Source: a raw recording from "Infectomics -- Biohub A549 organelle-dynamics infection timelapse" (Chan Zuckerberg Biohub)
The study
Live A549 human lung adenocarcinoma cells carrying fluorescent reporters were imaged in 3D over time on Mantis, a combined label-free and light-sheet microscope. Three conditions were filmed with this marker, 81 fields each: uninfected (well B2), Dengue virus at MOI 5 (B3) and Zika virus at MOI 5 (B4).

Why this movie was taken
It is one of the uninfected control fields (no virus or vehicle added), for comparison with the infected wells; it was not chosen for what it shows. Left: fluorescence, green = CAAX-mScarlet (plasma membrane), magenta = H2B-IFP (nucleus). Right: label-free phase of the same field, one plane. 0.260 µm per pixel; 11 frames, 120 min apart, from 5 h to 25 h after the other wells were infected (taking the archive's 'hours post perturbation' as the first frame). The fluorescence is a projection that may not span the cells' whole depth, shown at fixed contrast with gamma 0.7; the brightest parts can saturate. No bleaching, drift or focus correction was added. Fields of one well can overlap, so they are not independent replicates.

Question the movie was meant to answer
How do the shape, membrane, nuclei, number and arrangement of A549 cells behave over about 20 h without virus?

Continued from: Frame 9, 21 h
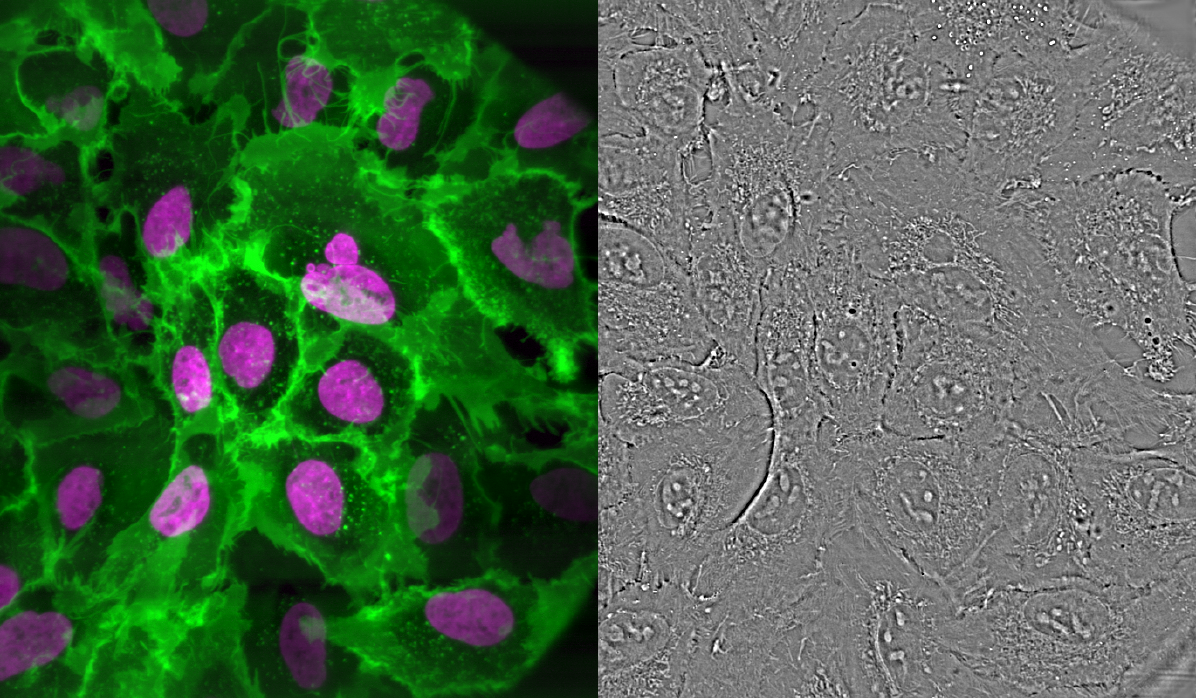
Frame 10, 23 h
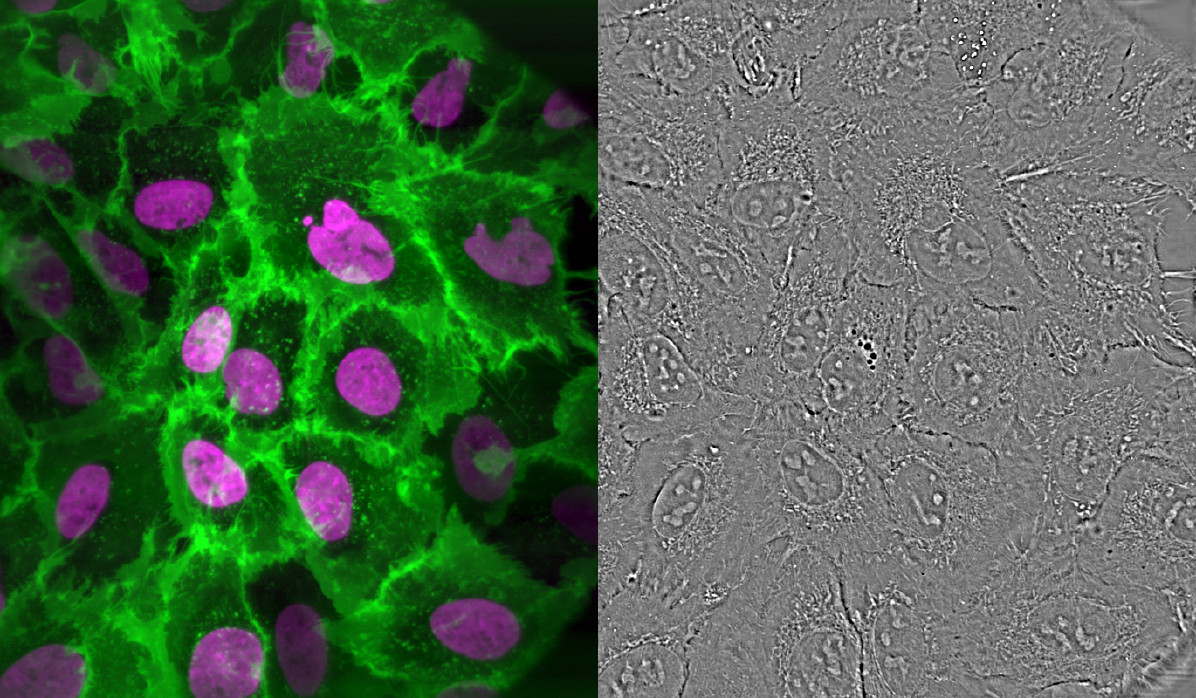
The cells spend this interval re-spreading and packing together, and no nucleus shows mitotic chromatin. The probable 19 h mitosis at the left now looks completed: its daughters' H2B has smooth outlines and phase shows nucleoli, as expected for G1. The upper border cell's daughters have moved from about 26 to 37 µm apart. Most gaps have closed. At the right, the retracted cell has re-spread its lower margin but keeps taut spikes along its outer edge.

Neighbours also slide past each other. The upper cell of the likely sister pair has climbed further, while the cell beside it moved down until their nuclei nearly touch. That neighbour now holds about five small phase-dark bodies, up from one or two at 21 h. The elongated 11 h daughter's nucleus has turned almost a quarter-turn in both channels, suggesting its cell has changed axis.

The vesicle-rich cell's lobe looks broad-based in H2B, but phase draws a bright boundary right across its base, so it is probably pressed against the main body rather than re-fused with it. The small round H2B body that has sat beside this nucleus for many hours now stands clear of it, perhaps a micronucleus, though a thin or out-of-projection link is possible.

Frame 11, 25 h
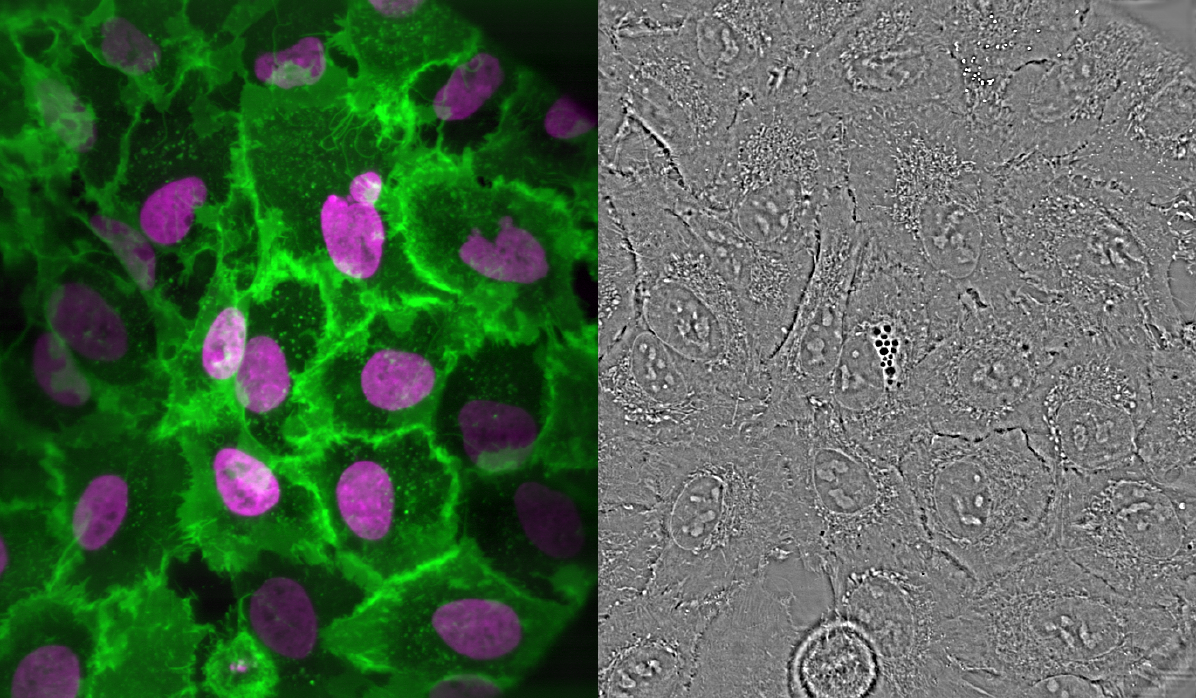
At the lower border, a cell has rounded up within these 2 h. Its large interphase nucleus at 23 h is gone from view, and phase now shows a thick-edged sphere about 20 µm wide beside newly bare substrate, while CAAX shows a smaller spiky body with a small, bright clump of H2B. The 17 h sphere looked much the same and was probably mitotic, so entry into mitosis is likely here, with most chromatin perhaps lying above the projected depth; detachment or death remains possible because the movie ends here.

Elsewhere the sheet has tightened: the right-hand cell's spiky edge has largely closed against its neighbours, and the upper likely sister has become spindle-shaped, squeezed between cells. The cell beside it, probably one of the 7 h daughters, has gone from about five to ten or more phase-dark bodies, each 1-2 µm wide. They are probably low-density fluid vacuoles, so vacuolation alone would not indicate infection.

The vesicle-rich cell's lobe again sits on a narrow neck, clear of the main body. The small round H2B body now shows only as a bright spot overlapping the nuclear tip, so its detachment stays unproven.

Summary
Uninfected A549 cells keep a loosely joined sheet in balance by crawling, dividing and re-spreading. Ruffled margins advanced over open substrate, while adhesions left behind were drawn into retraction fibres. At 5 h the cells bordered a gap covering roughly 15% of the field; this fell to about 6% at 11 h and below 2% from 13 h, as the vesicle-rich cell and the upper border cell spread and neighbours moved in. Six clear or probable divisions finished within the 2 h intervals ending at 7 h (one), 11 h (two, one cut by the lower border), 19 h (one, probable, from the 17 h sphere) and 21 h (two). Holes around the dividing cells grew at 7 h and opened at 11 h, probably because the rounding mother pulled off its neighbours; they closed almost completely within 2 h. Daughter nuclei then enlarged and regained smooth outlines and nucleoli, as expected for G1. A last sphere at 25 h is probably another mitosis, but detachment or death is not excluded. Between divisions, cells slid past one another and turned, and by 25 h they formed a tighter, still mobile sheet.

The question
This movie answers it partly. Shape cycles between flat, elongated and rounded, and CAAX margins alternate between ruffles, fibres and straight cell borders (5, 11, 17, 25 h). Most nuclei stay smooth interphase ovals, but lobed ones occur without virus. Visible nuclei rise from roughly 20 at 5 h to roughly 25 at 25 h; division contributes, but so do cells crossing the field edge, so this is not a growth rate. The sheet closes its gap while neighbours keep changing (5, 15, 25 h). No death is certain. Two-hour spacing hides most of mitosis, the projection can miss chromatin, and one field cannot represent the well or show a viral effect.

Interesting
First, the vesicle-rich cell's nuclear lobe lasted the whole movie, 5 to 25 h. Its base looked broad or narrow by turns in H2B, but whenever it looked broad phase still drew a boundary across it, so the lobe probably leaned onto the main body rather than re-fusing with it. Long-lived nuclear blebs that mostly last until mitosis are known in HT1080 cells (PMC13761373), and A549 nuclei rupture when actomyosin contractility is raised (PMC5527285), so a weak lamina under cytoskeletal force is one possible cause. I am confident of persistence, not of any change in the neck or of cause. Full z-stacks at 5-10 min intervals, lamin A/C and B1 staining, and actomyosin or microtubule inhibition would test it.

Second, sisters seem to separate on different schedules: the 11 h daughters near the vesicle-rich cell were probably apart by 13 h, the 7 h pair stayed together until 13 h and had split by 15 h, and the likely pair from the lower border stayed together until 19 h. Local space or junction strength might decide this. Confidence is moderate, since lineages cross 2 h gaps; faster tracking with an E-cadherin reporter would help.

Third, one cell's phase-dark bodies rose from none at 19 h to one or two at 21 h, about five at 23 h and ten or more at 25 h. They are probably fluid vacuoles, but defocused lipid droplets could invert contrast. Confidence in their identity is low; dextran uptake, LAMP1 and neutral-lipid dyes would distinguish them.

